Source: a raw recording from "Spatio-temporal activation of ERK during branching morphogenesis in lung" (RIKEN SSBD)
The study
Embryonic mouse lungs expressing the cytoplasmic ERK FRET biosensor hyBRET-ERK-NES are filmed by two-photon microscopy, either as an intact lobe or as mesenchyme-free epithelium in Matrigel with FGF1, FGF7 or the MEK inhibitor PD0325901.

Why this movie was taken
It is the FGF7 recording of isolated epithelium (E12.5 and Matrigel are inferred from the paper); a separate recording uses FGF1. FGF7 (100 ng/mL in the paper) was added about 4 h before recording according to the archive, but the available files start at number 51, so the exact time since addition is uncertain. Left: YFP (FRET) emission, grey, nuclei unlabelled. Right: same field, YFP/CFP ratio, blue (0.92, low ERK activity) through green to red (1.41, high), brightness following fluorescence; saturated pixels grey, colour unreliable in dim areas or debris. The apical side of the epithelium faces the lumen. One optical plane, so tissue can move through it; not registered; background subtracted, ratio smoothed, downsized, fixed contrast. 0.663 µm/pixel; 164 frames, 5 min apart, 0 to 815 min. Ten scattered black frames are missing files. Ratios are not comparable between movies.

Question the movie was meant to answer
With FGF7, how do the shape of the isolated epithelium and the level and distribution of ERK activity in it behave over time, if they change at all?

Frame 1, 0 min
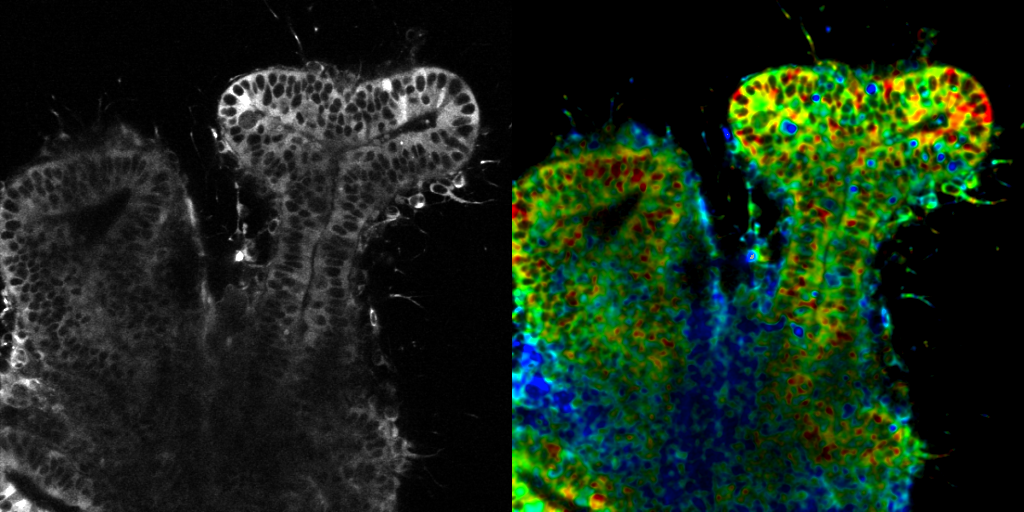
The system is embryonic lung epithelium, a tube of polarised cells whose apical faces line a lumen and whose basal faces here meet Matrigel. In the intact lung, mesenchymal FGF10 acts through epithelial FGFR2b and Ras–MEK–ERK to promote tip outgrowth. FGF7 uses the same receptor, but added to the medium it lacks the mesenchyme's local pattern. In earlier explant work, FGF7 tended to swell the epithelium into cyst-like sacs, while FGF1 or FGF10 favoured budding. The NES biosensor is excluded from nuclei and reports cytoplasmic ERK activity, so the movie can test whether shape and ERK patterning persist under a diffuse ligand.

FGF7 has probably been acting for hours already, so this is not an unstimulated baseline. The epithelium is still branched: a stalk with a slit-like lumen ends in a two-lobed tip, beside a broader bud with its own narrow lumen. Tall cells with elongated nuclei flank the stalk lumen. ERK activity is high but uneven, strongest in the outer walls of the two lobes, intermediate with scattered high cells in the stalk. Low values in the dim deep tissue are unreliable. Thin, protrusive cells outside are probably residual mesenchyme, and the rounded low-ratio bodies among the epithelial cells may be dying cells.

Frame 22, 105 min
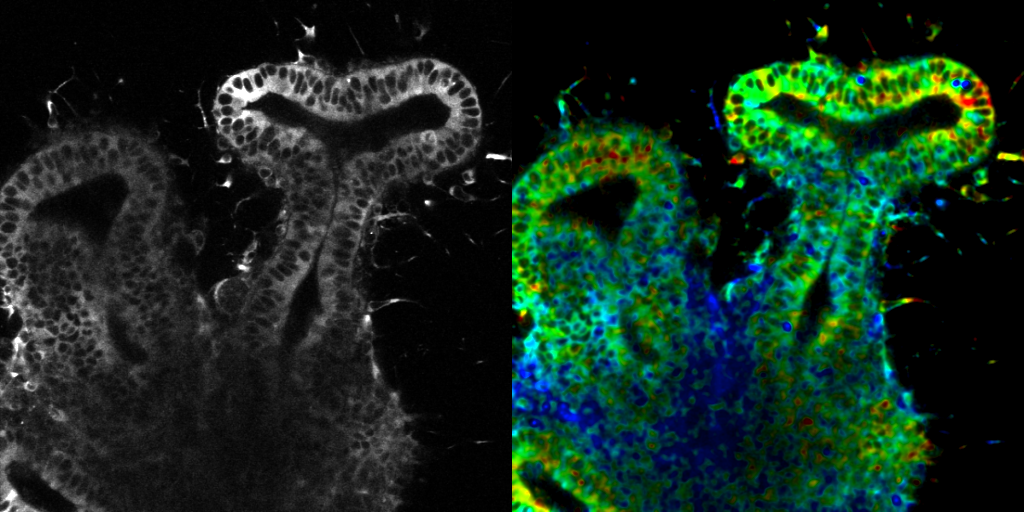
The epithelium is inflating from within: its lumens open at several sites at once. The slits in the two lobes widen and join into one cavity spanning the tip by about 70 min, the lower stalk lumen opens from about 35 min, and the bud's cavity enlarges while another appears below it. The tip's outer outline moves only 5–6 µm, so its cavity gains space mainly as its walls thin, whereas the bud's cap already advances by about 14 µm. Apical fluid secretion, which FGF7 is known to stimulate in lung explants, probably drives this. Tissue shifting through the optical plane could exaggerate it, since the tip walls looked nearly solid at first. The cleft between the lobes becomes shallower, as pressure would predict, and no new bud forms. Beside the lumen of one lobe, a rounded cell with no excluded nucleus is present for the first 5 min and gone by 10 min, so cell division is probably adding cells already.

ERK activity falls over the same period, most in the stalk, which loses most of its high cells. The tip, especially one lobe's outer wall, and the bud's cap fall less, so a tip-to-stalk difference sharpens although the ligand is diffuse. Negative feedback on the pathway is one possible cause. The sensor's YFP brightness stays constant, so bleaching is an unlikely explanation.

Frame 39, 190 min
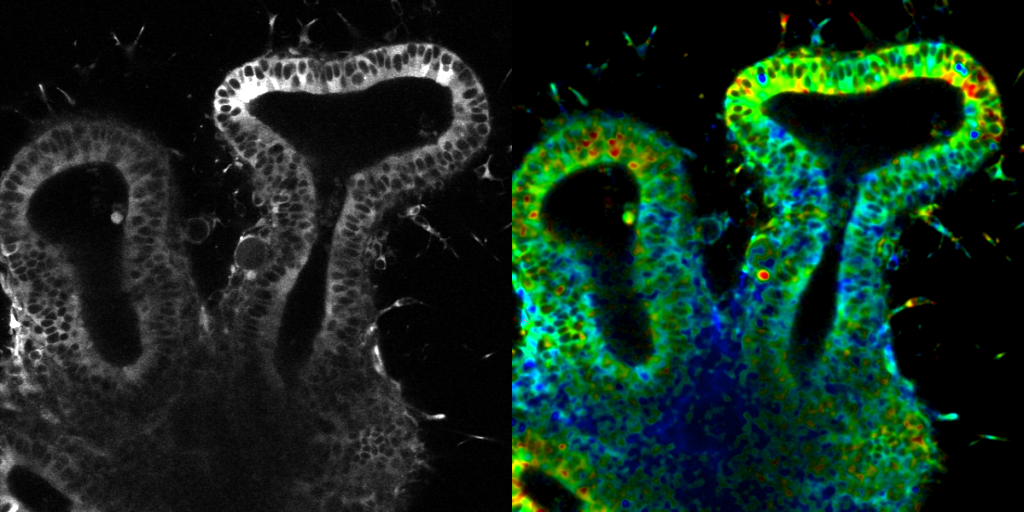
The fluid-filled spaces are now merging into continuous lumens. The bud's two cavities join into one elongated sac by about 150 min. The stalk's slit widens upward from its lower end until, by 190 min, its lumen meets the tip cavity through a neck that is still narrow and hazy, roughly 6–20 µm wide. The slit was already faintly visible, so this is probably reopening of an existing passage under rising fluid pressure rather than formation of a new lumen, though focal drift may contribute. The cleft between the lobes is almost flat, yet the wall stays a tall, ordered epithelium with only slight thinning, and the outline grows modestly. The two lobes are becoming one sac instead of branching further. From about 130 min a rounded cell lies free in the bud's lumen, probably shed from the wall.

ERK activity has not evened out. The tip's distal wall and the bud's cap stay high, with one lobe's outer wall highest, while the tip's floor and the stalk are low and the stalk is still falling. Because the ligand is diffuse, this persistent pattern suggests that epithelial cells differ in responsiveness, perhaps in receptor level or feedback. Stretch could also contribute, but the floor is displaced too and stays low, so inflation alone is a poor explanation.

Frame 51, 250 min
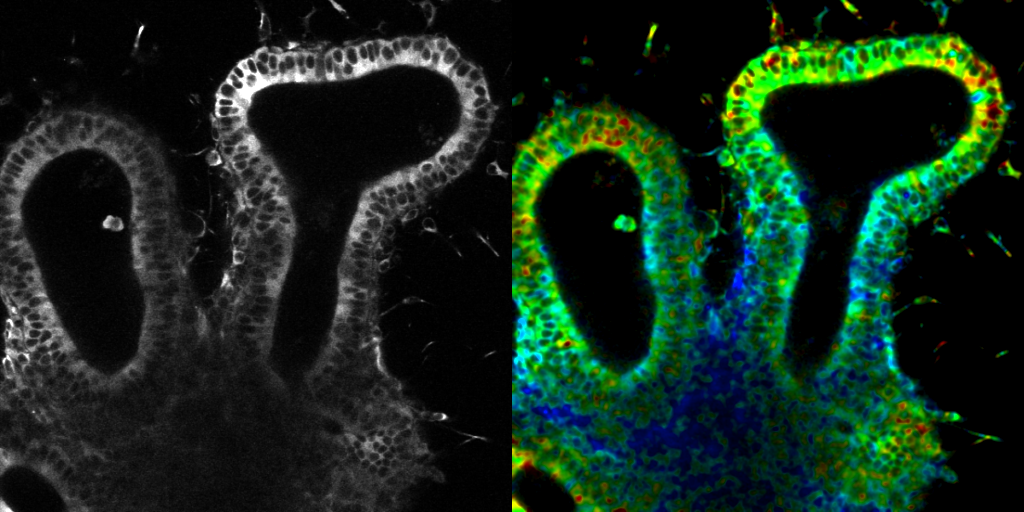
Fluid is now distending the whole connected lumen. The stalk's neck, still narrow and hazy at 190 min, steadily becomes a clear channel some 35–50 µm wide between tip and lower stalk, and the bud loses its waist and rounds into a smooth oval sac. The bud's lumen grows by about 70% in section while its outer profile grows by about 4%, so the cavity gains space largely at the wall's expense, although the caps of bud and tip also advance about 7–8 µm. The tip's distal wall thins modestly, with nuclei in a basal row and cytoplasm on the apical side. This suggests that cells are shortening and spreading under pressure, though one plane cannot exclude a shifted section. No new cleft or bud appears.

The early fall in ERK activity has ended, and a gradual rise begins. Activity stays highest in one lobe's outer wall and in the bud's cap, and both now increase, while most of the stalk remains low. The tip's floor next to that lobe also rises modestly from about 205 min: stretch may contribute, or more active lobe cells may be shifting into the floor as the corner unfolds. Uniform ligand and inflation still have not erased the tip–stalk difference.

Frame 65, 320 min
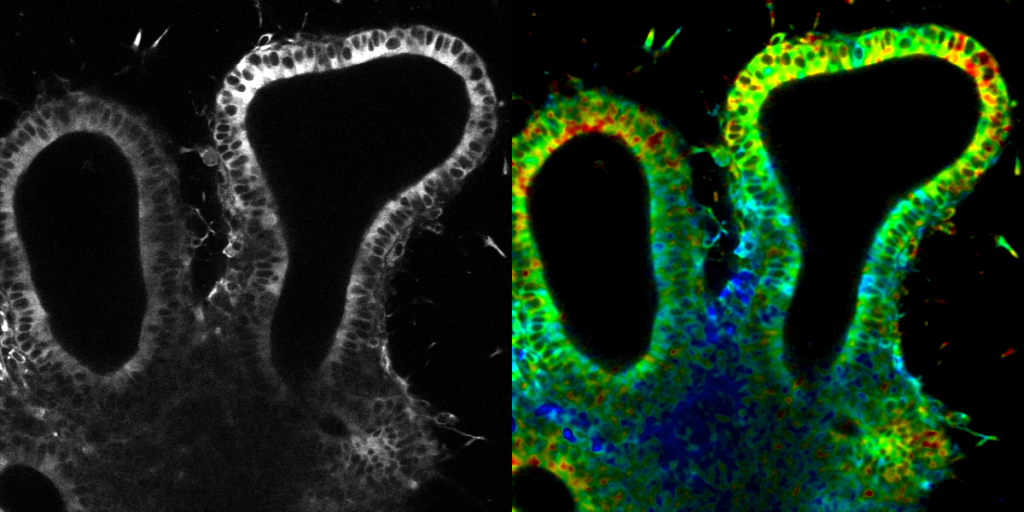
The expanding lumen is now unfolding the junction between tip and stalk. The angular shoulder where the tip's floor met the stalk swings outward into a smooth slope, so the T-shaped cavity becomes a funnel with little narrowing at its neck. The epithelium also keeps giving way outward: the more active lobe's distal wall and the bud's cap advance by about 7–8 µm, while the bud's base barely moves, and the bud's cap thins from about 32 to 28 µm. A small space opens beside the rosette of cells near the stalk's base, probably another lumen, and no new cleft forms.

ERK activity rises through most of the epithelium in view, including both lobes and the bud's cap. The band of high activity lengthens as the shoulder unfolds, spreading gradually from the lobe along the floor toward the neck, where low ratios become intermediate. Patches of wall followed through the unfolding mostly brighten in ratio as they move, so cells there are probably being activated rather than merely replaced by active neighbours sliding in. Stretch activates ERK in other epithelia and could contribute. The bud's cap stays high, and the stalk wall facing the bud hardly rises, so regional differences persist, but their boundary has shifted.

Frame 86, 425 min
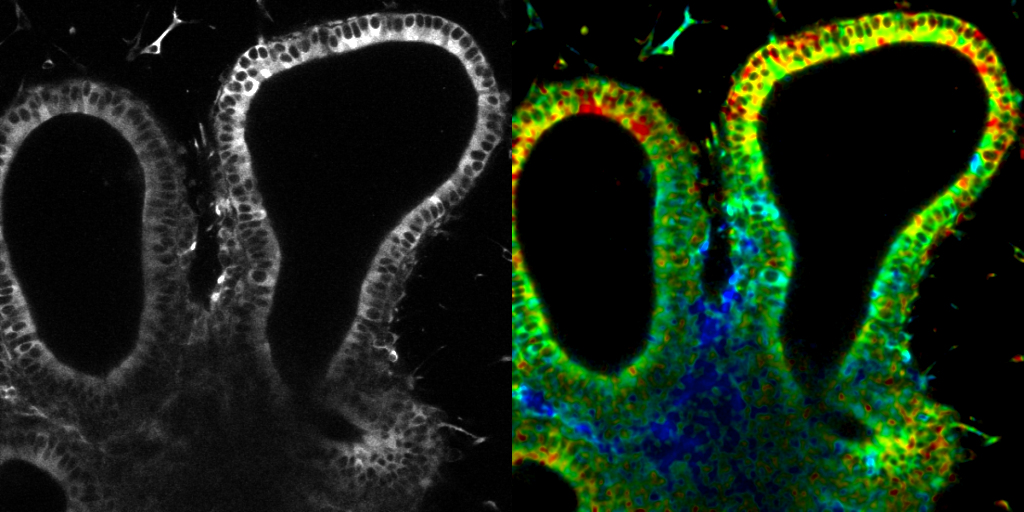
The tip is now expanding as one distended sac, and ERK activity is rising across it rather than staying concentrated in one lobe. The caps of tip and bud both advance by roughly 8–10 µm while the bud lumen's base stays nearly still, which argues against simple drift of the whole tissue. The bud broadens as well: its free flank, away from the stalk, moves outward by about 9–11 µm, but the flank facing the stalk moves only about 3 µm. The tip's floor thins from about 31 to 26 µm, whereas its distal wall keeps its thickness; both remain an ordered epithelium. Near the stalk base, the small lumen beside the rosette lengthens toward the stalk's cavity, with a hazy gap suggesting the two may be about to connect. No new bud forms.

Along the distal wall and into the less active lobe, intermediate ratios gradually become high, and the floor's active band persists with fluctuating hot spots. The stalk wall facing the bud rises much less and stays low, so the change is regional. The tip is therefore becoming more uniform within itself while the tip–stalk difference remains. Stretch could be adding to FGF7 signalling in the thinning floor, but the distal wall and the less active lobe gain activity without getting thinner, so thinning is not required for the rise.

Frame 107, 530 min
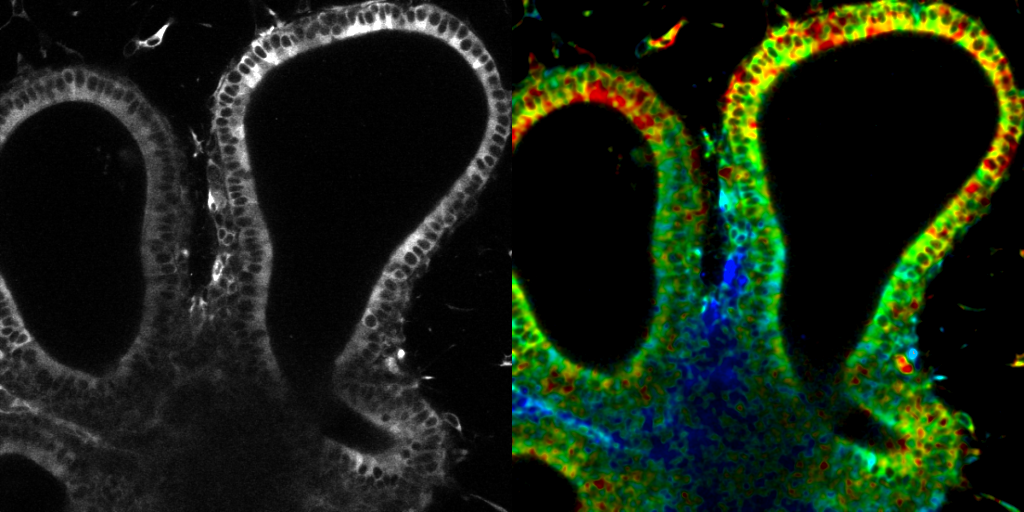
The stalk's fluid space has now taken in the small cavity beside the rosette. The hazy gap clears by about 495 min, leaving a side pocket open to the stalk lumen, and the rosette's cells now line it as a more ordered wall. The rosette was therefore probably a tangential cut through an existing branch whose lumen is reopening, though focal drift could also have brought the connection into view. I see no clear sign of a newly forming bud.

Inflation continues steadily elsewhere. The caps of tip and bud advance another 7–8 µm, and the bud's free flank spreads by a similar amount until much of it has left the field. The neck widens and its kink softens, and the tip's floor thins slightly further, consistent with pressure spreading the cells.

ERK activity rises a little more in both caps and along the floor, where scattered high cells flicker. The pocket's wall dips slightly as its lumen opens and then returns close to its earlier, mostly intermediate level with scattered high cells. Lumen opening therefore produces no lasting ERK activation here, although a different set of cells may now be in the plane. The stalk wall facing the bud still lags behind the tip.

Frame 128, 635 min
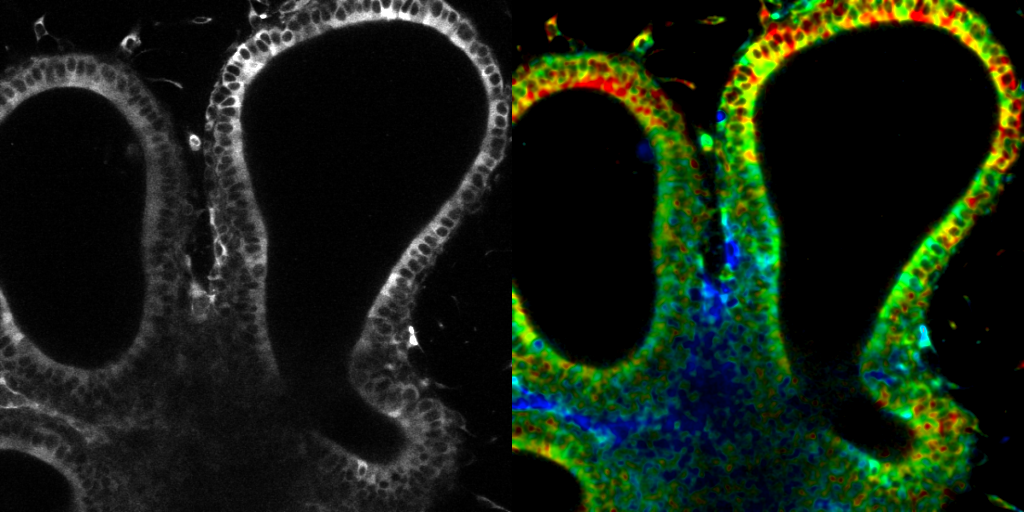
The reopened side branch is now inflating into a sac of its own. Its cavity widens steadily from a slanting slit into a rounded pouch broadly continuous with the stalk lumen, while its blind end bulges slightly outward. The wall between neck and pouch is left as a rounded ridge projecting into the lumen. This looks like a pre-existing branch point exposed by filling rather than a new bud, though focal drift remains possible. Elsewhere the caps of bud and tip advance another 7–9 µm, but the bud lumen's base shifts a few micrometres the same way, so part of that is probably translation.

ERK activity has settled into a stable pattern: high in both caps, flickering along the tip's floor, and lower in the bud's flank and lower stalk. In the pouch, high cells cluster at the bulging end while the ridge stays low. Outward-curving ends are therefore the more active regions here, which fits a proposed link between curvature and ERK, but inherited tip identity would give the same map.

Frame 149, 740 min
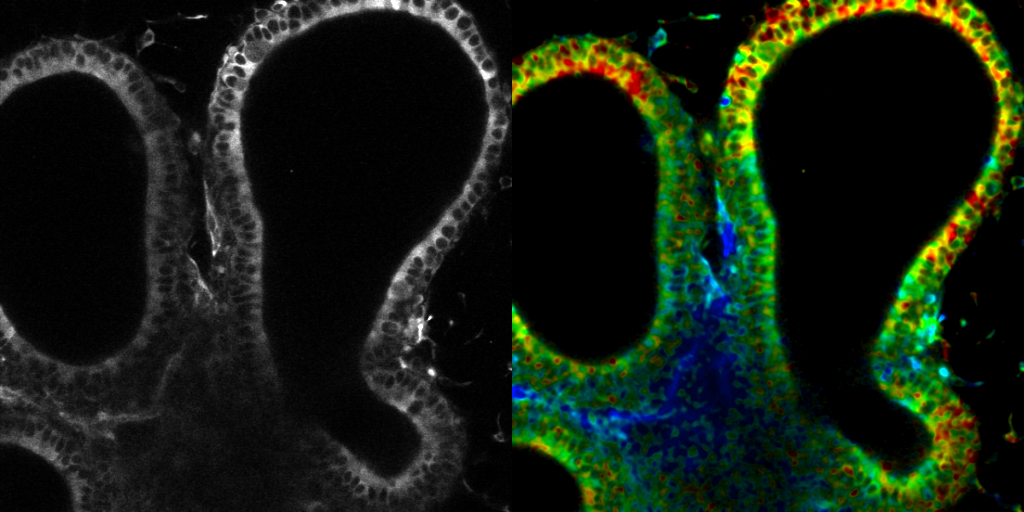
The sacs keep inflating without starting a new branch. The bud's cap advances about 10 µm, of which 1–2 µm may be translation, since the underlying tissue shifts the same way. Its flank facing the stalk hardly moves, but its free flank has left the field, so I cannot tell whether the bud is lengthening along its axis or swelling toward its free sides. The tip's cap advances roughly 7 µm, and the side pouch rounds and pushes outward by a similar amount. The bud's cap does not thin, so cell addition probably helps supply wall area. In the tip's shoulder, a cell with an enlarged nucleus rounds up by 735 min to about 14 µm across, and the sensor then fills the whole cell, as expected when the nuclear envelope breaks down; it is probably in mitosis.

ERK activity keeps its regional pattern, but its peaks move within it. In the bud's cap, the highest cells shift slightly from the crown toward the shoulder facing the tip, yet the flank below stays lower. More high cells also appear along the tip's nearly straight floor, so curvature alone is a weaker explanation than I suggested. Thin cells between tip and bud become a drawn-out, low-ratio strand. They are probably residual mesenchyme, which would lack the epithelial FGF7 receptor.

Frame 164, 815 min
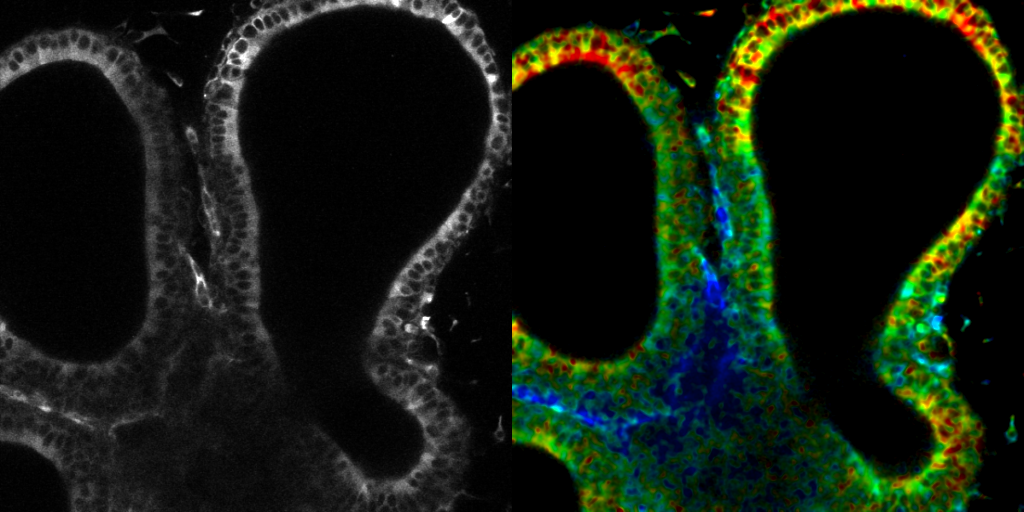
The epithelium ends the recording as smoothly inflated sacs, and no new bud has appeared. The bud's cap advances another 5–6 µm while its lumen base and its flank facing the stalk stay almost still; its free flank is outside the field, so the direction of growth remains uncertain. The tip's cap advances about as much or slightly less. The side pouch has nearly stopped enlarging. The large rounded cell in the tip's shoulder is gone by 750 min, a brief life that suits mitosis, but I cannot identify daughters, so its division remains unconfirmed.

ERK activity keeps its map: high in both caps and the pouch's blind end, lower in the bud's flank and deep stalk. Within the bud's cap, the peak moves back toward the crown, so the earlier shift to the shoulder was probably a fluctuation.

Overall, FGF7 here accompanies lumen expansion and loss of the original cleft, but not uniform ERK activation. ERK fell early, then rose in the tip to above its starting level and remained patterned. With diffuse ligand and little mesenchyme, the epithelium itself probably maintains that pattern; whether through receptor level, feedback or mechanics is unresolved.

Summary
FGF7, supplied without the mesenchyme's local pattern, accompanies inflation of a branched lung epithelium into fluid-filled sacs, in line with the cysts it induces in other mesenchyme-free cultures (PMC4251986). At 0 min, a stalk with a slit lumen ends in a two-lobed tip beside a broader bud. By about 70 min the tip's slits join into one cavity, by about 150 min the bud's cavities merge, and by 190 min the stalk meets the tip cavity through a narrow neck that widens to 35–50 µm by 250 min. Apical fluid secretion probably drives this, though focal drift may exaggerate the early opening. The cleft flattens and the neck unfolds into a funnel (250–425 min). The tip's distal wall does most of its thinning before about 320 min and stays ordered; its floor thins for longer. A side branch near the stalk base, probably pre-existing, connects by about 495 min and inflates into a pouch. The caps of tip and bud keep advancing to 815 min, with cell addition probably contributing; a rounded, probably mitotic cell is seen at 735–740 min.

ERK activity falls to a low at about 160–190 min, most in the stalk, then rises to above its starting level in the tip and bud cap by 425 min and levels off by about 585 min. Both caps stay comparatively high and the deeper stalk low.

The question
The movie answers partly. For shape, the answer is clear within this plane: lumens enlarge and merge, the cleft disappears, and no new bud is seen (0, 190, 425, 815 min). For ERK, activity does not become uniform. The median ratio goes from about 1.17 at 0 min to 1.11 at 160–190 min and 1.19 by 530 min. Activity remains high in the caps and lower in the bud's flank and stalk at 635 and 815 min, while individual hot spots fluctuate. Bleaching is an unlikely cause, because YFP brightness did not drop during the fall and the ratio later rose, but dim depth and shifting planes leave absolute levels uncertain. From about 500 min parts of the tip and the bud's free flank are outside the field. In the companion FGF1 recording, a bud forms, elongates and begins to split, and ERK is also high at the tips, so a tip-high pattern is not special to FGF7. One explant per ligand, without an unstimulated baseline, cannot show that FGF7 causes these changes or what sets the pattern.

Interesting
1. The facing walls of bud and stalk stay taller and lower in ERK than the tip's thin free floor (425–815 min). Contact might limit stretch or ligand access, or these may be different cell types. In FGF10-treated epithelium, ERK follows outward curvature at E12.5, and tips are thinner than ducts (PMC11364422). I am fairly sure of the pattern, not its cause. Separating the branches, imaging labelled FGF7 and staining for SOX9 and SOX2 would distinguish these.

2. Wall thinning and ERK do not track each other. The tip wall thins most at first, while ERK falls. Later ERK rises in the floor as it thins, but also in the distal wall (320–425 min) and the less active lobe, which keep their thickness; the pouch opens with no lasting change (425–530 min). Stretch alone is therefore a poor explanation, unless cells adapt to it or differ in competence. Confidence is moderate because thickness in one plane does not measure stretch. Draining or reinflating the lumen during 3D imaging, with a phospho-dead sensor control, would test it.

3. The bud expands unevenly: at 320–425 min its cap and free flank each move outward by about 9–11 µm, while the flank facing the stalk moves about 3 µm and then stays almost still. The neighbouring stalk or the strand of cells between them may confine that side, or its lower ERK may mean less growth. Confidence is moderate from one plane, and the free flank later leaves the field. Cell tracking, EdU labelling and removal of the neighbouring stalk, with and without MEK inhibition, could separate these.

